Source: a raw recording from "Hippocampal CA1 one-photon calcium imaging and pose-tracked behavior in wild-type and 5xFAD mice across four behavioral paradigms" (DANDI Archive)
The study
The collection (201 sessions, 47 mice, four paradigms) was made to ask how hippocampal CA1 cells represent place, movement, objects and context across days, genotypes and treatments.

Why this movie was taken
Day 2 of 4 daily 10-min sessions in a 44 x 44 cm arena with four fixed objects. Wild-type C57BL/6J male, 6 months, freely moving; no drug listed. Dorsal CA1 is filmed through a GRIN lens with a head-mounted miniscope; GCaMP6s (AAV, CAG promoter) brightens as calcium rises in active neurons. Left: fluorescence. Right: local dF/F above each pixel's 30th percentile, diffuse background subtracted, black 0 to white +59.5%; field-wide changes show only on the left. Pixels 2.33 µm. The 59.52 s clip starts 184 s into the session; 169 frames, each averaging 7 camera frames (about 0.35 s), so fast events blur. Authors' motion-corrected, lossy video (blocky texture); bleaching uncorrected. Scored: rearing 10.8-11.3 s; centre 11.9-12.9, 23.2-29.3, 42.1-49.6, 58.4-59.4 s; corner 0-7.0, 10.2-11.9, 13.0-18.3, 53.6-56.8 s; fastest 2-s mean 12 cm/s at 42-44 s; no object visits listed. The animal is not shown.

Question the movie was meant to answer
Which CA1 cells change in calcium, when and where in the field, and does this relate to the mouse's position, speed or rearing?

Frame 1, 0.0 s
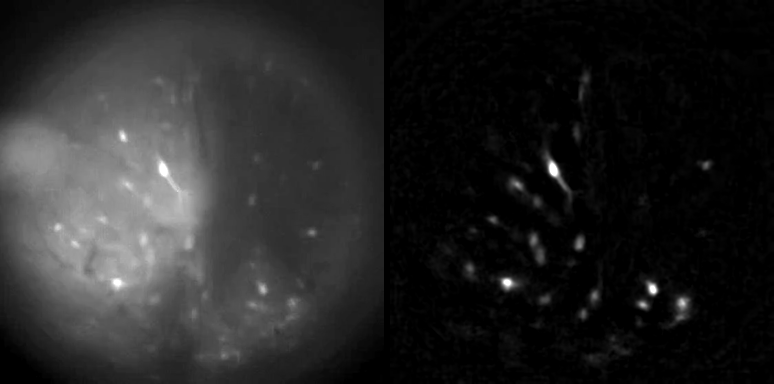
The tissue is dorsal CA1, where pyramidal neurons fire in bursts as the mouse passes through their place fields while local interneurons shape the timing and gain of that firing. Spikes open voltage-gated calcium channels, and GCaMP6s reports the calcium entry; its slow decay means brightness outlasts firing by a second or more. The CAG promoter is not restricted to pyramidal cells, so interneurons, and possibly some glia, may be labelled too. The experiment asks which cells become active as the mouse moves between corner and centre, changes speed or rears.

As the clip opens, the mouse is in a corner and a sparse set of roughly 15 to 20 cells already sits above its own low calcium level. The strongest has a filled soma with calcium signal extending along a process from each end, one long and bent, probably dendrites; its class cannot be settled from shape alone. Other strong somata lie scattered in the lower field, without one active cluster. Some cells bright in raw fluorescence, including one beside this neuron, are nearly absent in dF/F, so they are near baseline, perhaps with high resting indicator. The dimmer half of the field may reflect vessel shading, weaker expression or depth, not silence. One frame cannot link any cell to the corner.

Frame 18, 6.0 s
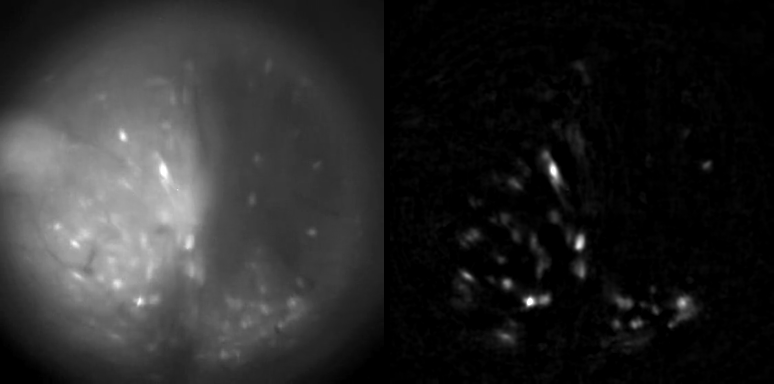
While the mouse stays in the corner, nearly still at about 1 cm/s, the active CA1 set turns over instead of one group holding steady. A neuron beside the border of the dim half fires twice: its calcium surges by 1.8 s, falls by 3.9 s, surges again by 4.6 s and is decaying at 6.0 s. This fits two separate spike bursts, each with a fast rise and slow GCaMP6s decay. Two adjacent lower cells come up together at about 2.8 s, but by 6.0 s one far outshines the other, so neighbours do not simply share input. Meanwhile the brightest soma in the dim half's lower group fades within about 4 s, and a lower-left cell weakens later. A diffuse patch flares near 5 s, probably out-of-focus cells or neuropil.

The long neuron stays high to about 5.7 s, suggesting sustained or repeated firing. At 6.0 s a faint lengthening strand runs from it toward the border, probably a dendrite or an out-of-focus neighbour, since the tissue around it moves sideways by less than 1 µm.

With zone constant and almost no locomotion, a change of place cannot easily drive the turnover; small head movements or internally generated bursts may. In head-fixed mice, CA1 place cells also keep firing during immobility, with shifts in arousal changing their rate (PMC13400744).

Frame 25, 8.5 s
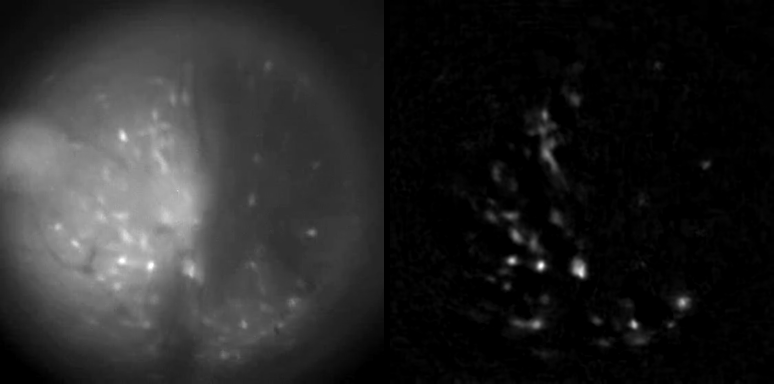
CA1 activity passes to a different set of neurons as the mouse leaves the corner at 7.0 s for the wall, moving slowly. First, while it is still there, the soma just below the twice-active border neuron surges by 6.4 s, peaks around 6.7-7.1 s and then decays. This is probably a strong spike burst followed by slow GCaMP6s decay. The border neuron fades as its neighbour peaks, so the two are not driven together. Diffuse fluorescence across the field also rises by several percent around 6.0-7.1 s, as the mouse begins to move, which could be neuropil and out-of-focus firing, though one-photon imaging cannot separate that from blood-flow or light changes.

By 7.8 s, after the exit, another soma to the left is strongly active, a loose band of mid-left cells has risen, and cells above the long neuron appear. The brighter lower-left cell of the earlier pair has faded. This timing fits position- or movement-related recruitment, but one exit cannot establish it, and a small focus shift could contribute.

The long neuron's soma dims, so its high calcium was not indefinite. Its tapering extension persists in place through 7.1 s, favouring a real process. One cell in the dim half's lower group stays active throughout.

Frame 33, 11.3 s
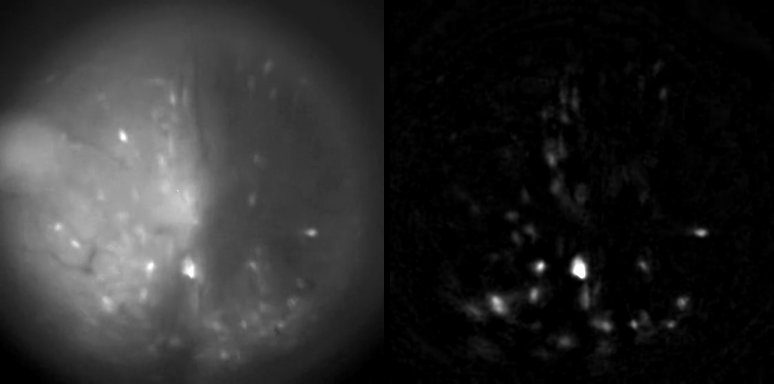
The border neuron that peaked near 7 s fires a second, sustained burst. Its calcium decays until 9.6 s, jumps by 9.9 s and reaches or exceeds the display ceiling by 10.3 s, staying high through 11.3 s, as renewed or continued firing plus slow GCaMP6s decay would give. The rise precedes both the scored corner entry (10.2 s) and rearing (10.8 s), so rearing did not start it; approach to the corner from the wall is possible. The soma to its left strengthens from 9.6 s and fades by 11.3 s, while the mid-left band recruited after the earlier corner exit dims as the mouse returns.

Around rearing, lower-left cells brighten, the dim half's lower pair weakens, and a far-side cell already bright in raw fluorescence begins a calcium rise, faint at 10.6 s and clear by 11.0 s. It climbs over several successive frames in one place, and the tissue around it moves sideways by less than 1 µm, so a real transient fits better than a brain shift. Its timing allows rearing- or corner-related firing, but there is only one bout. Light outside the lens also rises during rearing, so part of the field-wide brightening is stray light, not calcium; the compact local rises are not explained by it.

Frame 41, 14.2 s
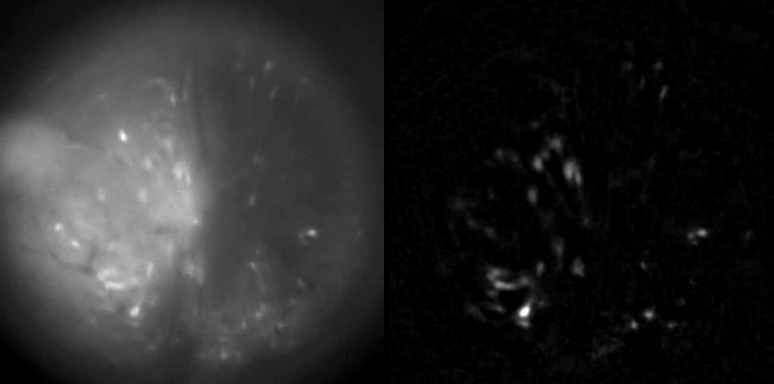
Firing passes from the border neuron to a tight lower-left neighbourhood, where adjacent elements come up one after another. The border neuron's calcium falls steadily after 11.7 s, as expected if its burst has ended. The soma to its left rises again by 12.0-12.4 s and then decays. Below it, one soma flares at 11.7 s, several neighbours are up by 12.4 s, and a soma at the lower edge then stays strong while thin curved elements appear on the far side of a dark gap by 13.8-14.2 s.

Raw fluorescence also rises there, so this is not created by background subtraction, though subtraction may deepen the gap. The curved elements may be dendrites or stretched cells. Such seconds-long local spread could be sequential bursts, focus drift or a slow calcium wave like those reported after synapsin-driven AAV indicator expression in CA1, which were 200-300 µm wide and advanced at 5-25 µm/s (PMC11265795); whether the CAG vector used here does the same is unknown.

Cells higher along the border strengthen meanwhile. The scored corner-centre-corner switch is too brief to explain the sequence, which continues after the return. The far-side cell peaks near 12.0 s and decays slowly, as after a spike burst.

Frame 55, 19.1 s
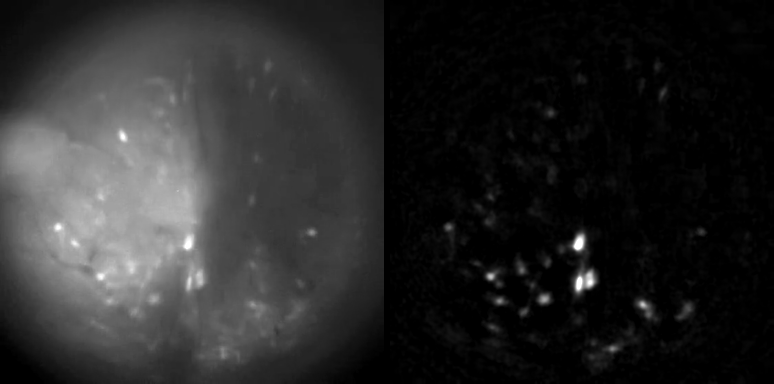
CA1 firing keeps moving between small groups, ending in a strong burst at the lower border of the dim half. One of two touching somata there shows a small, brief rise at 17.0-17.4 s that falls away. Both then jump by 18.4 s, just after the mouse leaves the corner (18.3 s) and starts to move faster, at about 7 cm/s. A third soma just above them rises from 18.8 s, also clearly in raw fluorescence; it sits where the twice-active border neuron fired at 2 and 5 s, so it is probably that cell firing again. Such fast, compact rises fit spike bursts in separate neurons. Movement out of the corner may have contributed to the main burst, though the small earlier rise came without it. The pair may share input; in freely moving mice, neighbouring CA1 place cells were no more alike in field location than distant ones (PMC12933062), so closeness alone does not predict a shared place field.

Earlier, the lower-left group breaks up into discrete spots that persist for several seconds, and a pair in the dim half surges by 15.9 s, before the border cells lying between them and that group. That order argues against one smoothly travelling calcium wave. Cells higher along the border fade, though their changing streaks around 14.9-15.9 s may partly reflect a focus shift.

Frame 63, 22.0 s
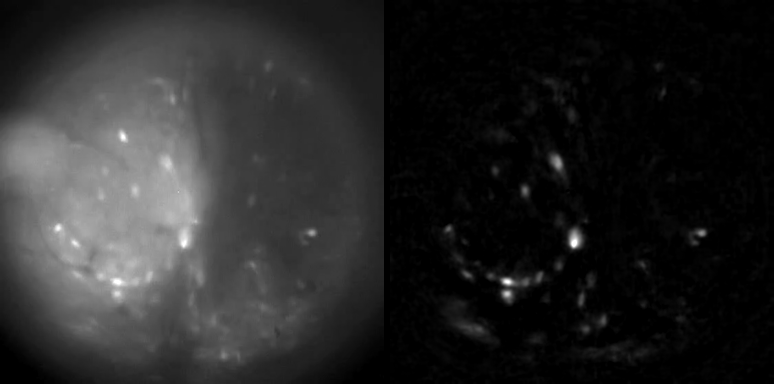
CA1 activity hands over between touching neurons at the border while the mouse moves along the wall at 6-7 cm/s. The lower pair, still strong at 19.5 s, drops sharply by 20.2 s and is faint at 22.0 s. The soma above it peaks at 19.1 s and also decays steadily. A second soma, only about 11 µm to its left, rises abruptly at 20.2 s, peaks near 20.9 s and stays strong, also in raw fluorescence. The overlap makes the pair look like one large, long-active cell around 20.5-20.9 s, but the centre of the signal moves while surrounding tissue does not, so two neighbours firing in turn fits best.

Lower-left, one soma flares by 20.2-20.5 s and dims by 21.6 s; at 22.0 s a distinct cell just above it brightens, and several elements form a beaded arc toward the border. These are probably neighbouring neurons, or a process, along a tissue edge.

Higher up, a hazy patch, also visible in raw fluorescence, precedes a compact soma by 21.6 s. That could be neuropil or out-of-focus activity, or a focus change. The far-side cell strengthens again and gains a small companion. Without position along the wall, place tuning remains open.

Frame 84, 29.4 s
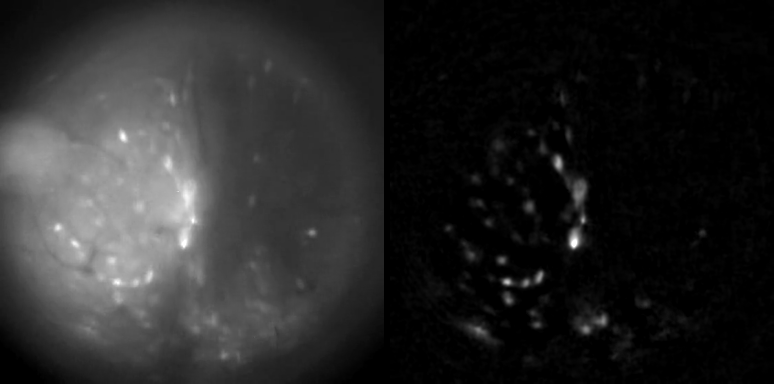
CA1 recruits a tight group at the near end of the dim half's lower row before the mouse reaches the centre, then many active cells dip and recover together while it stays there. The group is dark at 22.0 s and at its peak at 22.3 s, with strands fanning from it, also in raw fluorescence, then decays over about 2 s. This fits near-synchronous spiking with calcium in some dendrites, and it precedes centre entry (23.2 s), so crossing that boundary did not trigger it. A soma above the beaded arc flares by 23.4 s, just after entry, and is faint by 24.4 s.

The long-active border soma stays strong through 25.5 s, but it, the arc and cells higher along the border weaken by 26.9 s and return by 28.3 s. Diffuse fluorescence falls about 10% with them and recovers by 27.6 s, while a steadily bright upper-left soma keeps its brightness and sharpness and the mouse barely moves. A brief loss of shared excitation, or shared inhibition, therefore fits better than a focus shift, though focus can differ across the field. One soma below the arc, which rises at 25.9 s, keeps most of its signal.

The far-side cell fades slowly and stays low. Within the arc, the once-dominant bead falls relative to the others, favouring separate neurons over one process.

A strand along the border, possibly a dendrite or neuropil, appears at 25.5 and 28.3 s. On its course a broad patch flares by 28.7 s, also in raw fluorescence, probably an out-of-focus soma. It begins about 0.6 s before centre exit (29.3 s), so exit did not trigger it.

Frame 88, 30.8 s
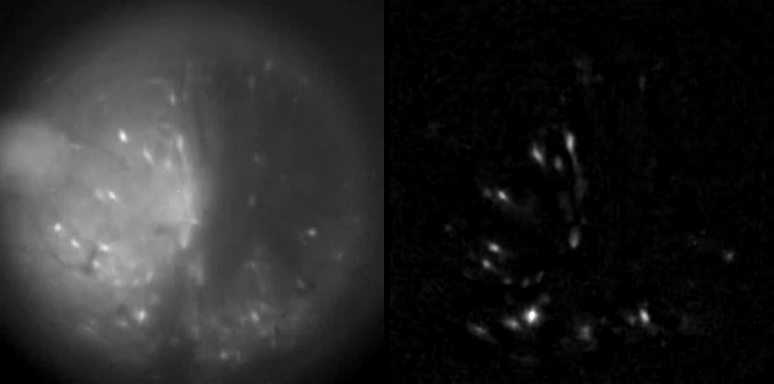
CA1 shifts firing to another scattered set in the second and a half after the mouse leaves the centre for the wall (29.3 s). A soma below the beaded arc goes from near-dark at 29.4 s to bright by 29.8 s, reaches the display ceiling at 30.1 s and then falls. The arc dims only modestly during that first step, so this is probably a real spike burst in one neuron, not a focus change. A cell in the dim half's lower group rises almost in parallel. They may share input, but one co-rise cannot show it.

The long-active border soma loses calcium steadily, as expected if its firing has stopped. The broad patch above it fades, leaving two faint strands, so dendrites or neuropil may have contributed as well as an out-of-focus soma.

By 30.5-30.8 s, mid-left and lower-left somata, upper border cells and a different far-side cell appear as the arc dims. Many are elongated and replace rounder spots, so a focus shift may contribute to this later turnover. Exit-related recruitment remains possible.

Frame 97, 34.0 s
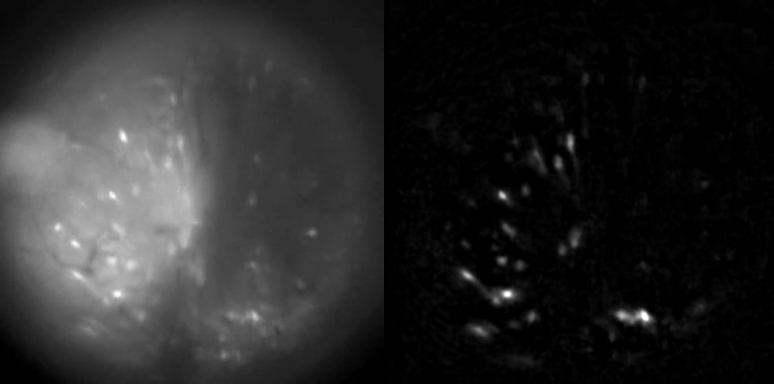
A tight cluster in the dim half's lower group fires a strong, near-synchronous burst while the mouse moves slowly along the wall. One member, active just after centre exit, decays until 31.9 s. From 32.2 s it surges again with at least two touching neighbours, reaching the display ceiling by 32.6-32.9 s, also bright in raw fluorescence, and they remain strong through 33.3 s. Such a rise fits renewed spiking in several neurons, probably with shared input, though scattered light may make them look more alike. The soma below the beaded arc keeps decaying, so its earlier co-rise with that member did not continue as paired firing.

Upper border cells dim at 31.9 s and return at 32.6 s as mid-left spots change, which a focus shift could partly explain. By 34.0 s two lower-left spots joined by a thin strand brighten, also in raw fluorescence: probably a process, or neighbouring cells along an edge. The brighter one lies where a soma flared at 20.5 s, so the same neuron probably fired both times, each with the mouse by the wall. No scored zone change explains this turnover.

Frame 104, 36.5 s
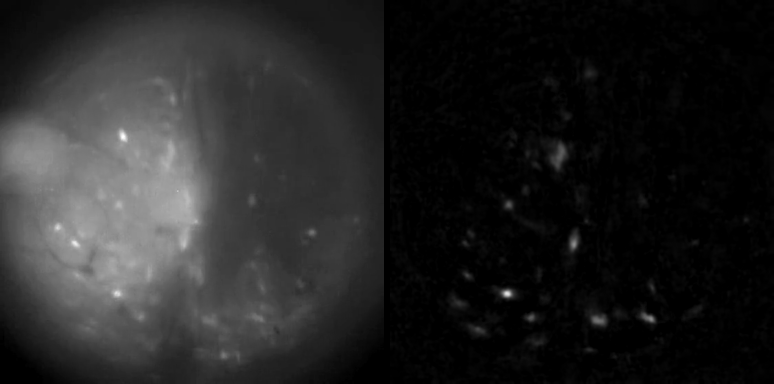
CA1 activity thins out as most of the mid-left set goes quiet and the mouse slows by the wall, while a few neurons keep high calcium or start new bursts. The brighter lower-left soma on the thin strand reaches the display ceiling by 34.4 s and stays strong, though smaller, to 36.5 s. Its strand and the spot at the other end fade sooner, which fits either a process clearing calcium faster than its soma or a separate neighbouring cell. A soma just below, at the site of the burst near 30 s, brightens again to about 34.7 s and decays.

Along the border, two elements joined by a faint bridge brighten by 34.4 s, also in raw fluorescence. The upper one fades to haze by 35.4 s, but the lower stays compact and active, so they are probably separate neurons; the lower sits where the long-active soma fired from 20 to 30 s. The dim half's burst cluster decays, and a cell on its near side rises from 35.8 to 36.1 s.

Many mid-left cells weaken together by 35.4 s, and diffuse fluorescence falls about 10% by 36.5 s. A steadily bright upper-left soma stays sharp meanwhile, so falling population activity explains this better than a focus shift. The broad glow at the upper border is then probably an out-of-focus cell becoming active. No scored zone change accompanies this.

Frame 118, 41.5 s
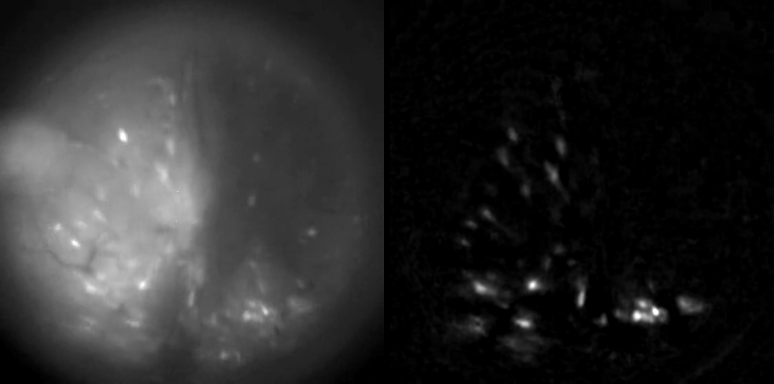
A row of neurons in the dim half's lower group becomes active one after another while the mouse moves slowly along the wall. A small cell rises at 37.2 s. Its neighbour then surges to the display ceiling by 37.9-38.3 s, also bright in raw fluorescence, and stays strong through 39.7 s. Cells farther from the border come up from 38.6 s, one flares at 40.4-40.7 s as that soma declines, and the outermost follows by 41.1-41.5 s. Activity spans about 150 µm in 4 s, roughly 40 µm/s, but in unequal jumps with each cell brightening in place. Sequential bursts are therefore likelier than the slow plateau-like waves reported after AAV indicator expression in CA1, which moved at 5-25 µm/s (PMC11265795), though a short local wave is not excluded.

The lower-left soma's calcium decays until it is faint at 40.7 s. At the upper border the broad glow peaks near 36.8 s and fades as discrete cells and mid-left spots come up by 38.3-39.0 s.

By 41.5 s several lower-left cells, an elongated border element and a far-side patch appear almost together. This just precedes centre entry and the fastest running, so movement-related firing is possible. An upper-left soma also looks about a tenth wider then, so a small focus change at movement onset may contribute.

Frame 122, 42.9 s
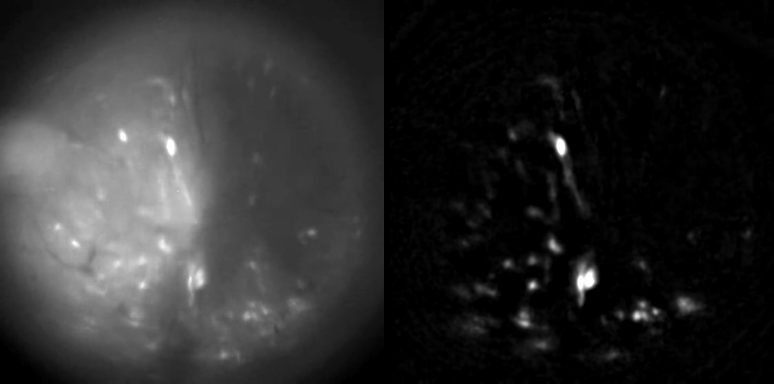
CA1 starts two strong bursts at the border of the dim half as the mouse enters the centre and runs fastest. An upper border neuron, weak at 41.5 s, brightens by 41.8 s and holds the display ceiling from 42.2 s, probably through sustained spiking. A tapering strand runs from it along the border, rising almost with the soma and also visible in raw fluorescence. This suggests calcium entry into a dendrite as well as the soma, though its hazy far end could be another out-of-focus cell.

The burst begins before scored centre entry (42.1 s), so crossing that boundary did not trigger it; approach or acceleration might have. Lower on the border, two touching somata appear at 42.5 s and are very bright by 42.9 s, so their rise follows entry. They lie within about 5 µm of the pair that fired around 18-20 s, so they are probably the same cells; both times the mouse had just sped up, which makes movement a candidate trigger.

Diffuse fluorescence climbs to about 15-20% above its level three seconds earlier, far more than the faint rise in stray light, so broad neuropil and cell activity probably grows with running, though blood flow or motion could add to it. The dim half's lower row and the bright lower-left soma decline, while mid-left spots fade or change shape, which a focus change during running may partly explain.

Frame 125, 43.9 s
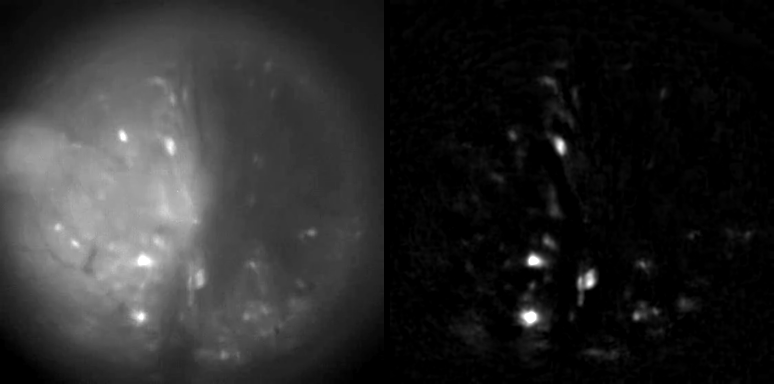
CA1 firing passes from the border neurons to two lower-left somata while the mouse is still in the centre and running at its fastest. The upper of the two jumps by 43.2 s. The lower, only a weak elongated patch until then, becomes a compact bright soma at the display ceiling by 43.6 s and still saturates it at 43.9 s. It lies where a soma below the beaded arc burst near 30 s with the mouse by the wall, so this is probably one neuron whose firing is not confined to a single zone. Both also brighten in raw fluorescence as most surrounding cells dim, so separate spike bursts are more likely than a focus change. An element between them lengthens at 43.2 s but then fades, giving little support to one wave sweeping through. Their rises follow centre entry by about 1 to 1.5 s, so place- or speed-related firing is possible but unproven.

The upper border neuron loses a little calcium, and its strand is nearly gone by 43.9 s while the soma stays bright. A thin dendrite, with more membrane per volume, would clear calcium faster, though out-of-focus signal fading is also possible. In the lower border pair, the narrower member fades faster than its partner, favouring two cells with separate firing.

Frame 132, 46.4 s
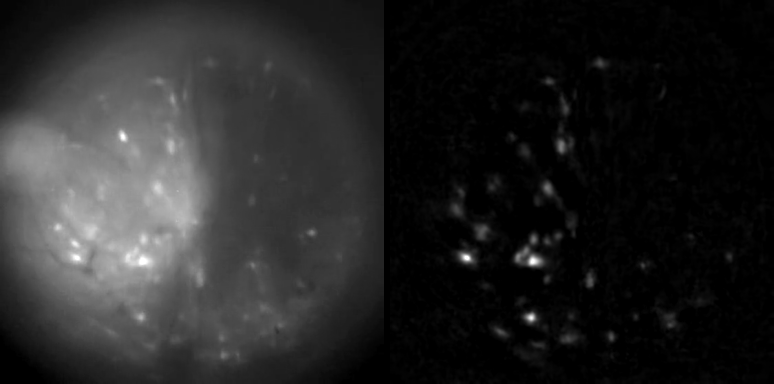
CA1 fires a new burst along the border, then a broad mid-left and lower-left population comes up as the fastest run ends, with the mouse still in the centre. The upper border neuron's soma brightens again at 44.3-44.6 s and its strand returns faintly with it, well below its earlier peak, suggesting brief renewed spiking with some dendritic calcium entry, or a small recovery of focus. Beside its lower end, haze grows by 44.6 s, also in raw fluorescence, and resolves by 45.3 s into a soma-like spot with a tapering tail, probably a neuron and its process, before fading.

The lower of the two lower-left somata and the lower border pair decay steadily, as after bursts. The upper one weakens as neighbours join it by 45.3-46.1 s, then brightens again, while a far-left soma becomes strong. Slowing or a new position could recruit these cells. Many mid-left spots return together as the upper border soma splits into two elements, and an upper-left soma that looked wider during the run sharpens again, so focus recovery after running probably contributes.

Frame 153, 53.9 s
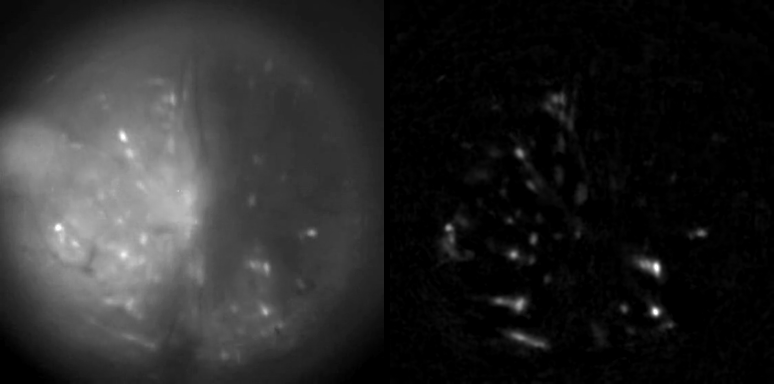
CA1 goes through a dip in activity, then recruits new lower-left cells as the mouse leaves the centre and runs along the wall at about 9 cm/s, and finally two cells in the dim half. The upper lower-left soma stays at the display ceiling to 47.5 s but is faint by 48.9 s, while the mouse is still in the centre. Many cells weaken with it, so focus shift may contribute, but this soma stays low as others return, suggesting its firing truly ended.

A lower border element rises from 49.2 s, just before centre exit (49.6 s), and peaks at 50.0 s; two spots in the row above the fading soma are strong by 50.3 s. The border element fades first. The exit and the second-fastest run of the clip fall together here, so place and speed cannot be separated. Below, the earlier soma decays as an adjacent one rises from 48.5 s and peaks near 51.4 s, so separate neurons hand over activity. A far-left soma climbs slowly from 48.5 to 53.1 s, unlike the abrupt bursts elsewhere, as sustained or accumulating firing would give.

Two dim-half cells then flare, also in raw fluorescence. The lower begins by 53.1-53.5 s, before corner entry (53.6 s); the upper jumps at 53.9 s, just after it. Several cells now show sideways tails while others stay round, so dendrites or tilted tissue fit better than uniform motion smear.

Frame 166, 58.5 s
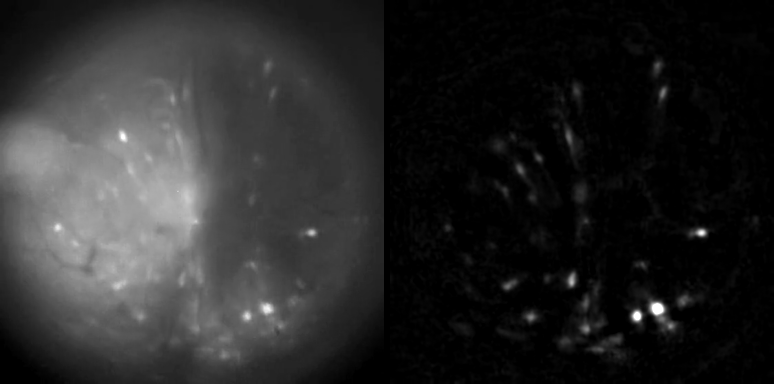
CA1 passes activity from the corner-entry cells along the border and lower left, then to the dim half's lower group as the mouse nears the centre. A lower border soma, near-dark at 53.9 s, reaches the display ceiling by 54.6 s with a short fan above it, then decays to 57.0 s, as after one strong burst. It lies where one member of the border pair fired around 18-20 and 42-44 s, so it is probably that neuron, this time with the mouse slow in a corner. The fan fades before the soma, so it is probably proximal dendrites or neuropil. By 57.7 s an element just beside it brightens, offset enough to be a second neuron.

Lower-left, the arc peaks near 56.0 s and a soma below it near 57.0 s. Of the two dim-half cells, the upper fades while the lower stays active. At 57.4 s a larger, rounder soma lights up against it, centred about 6-8 µm away, also in raw fluorescence, so a touching neighbour probably starts to fire. A cell farther out rises at 55.6 s and decays. The soma nearer the border, dark until 57.4 s, rises from 57.8 s and is very bright by 58.1-58.5 s, so it begins before centre entry (58.4 s). It occupies the site of the soma that dominated this row at 38-40 s. Two upper dim-half cells emerge after corner exit (56.8 s), also in raw fluorescence. Movement could recruit them, but rounder mid-left spots become elongated then, so a focus shift may contribute.

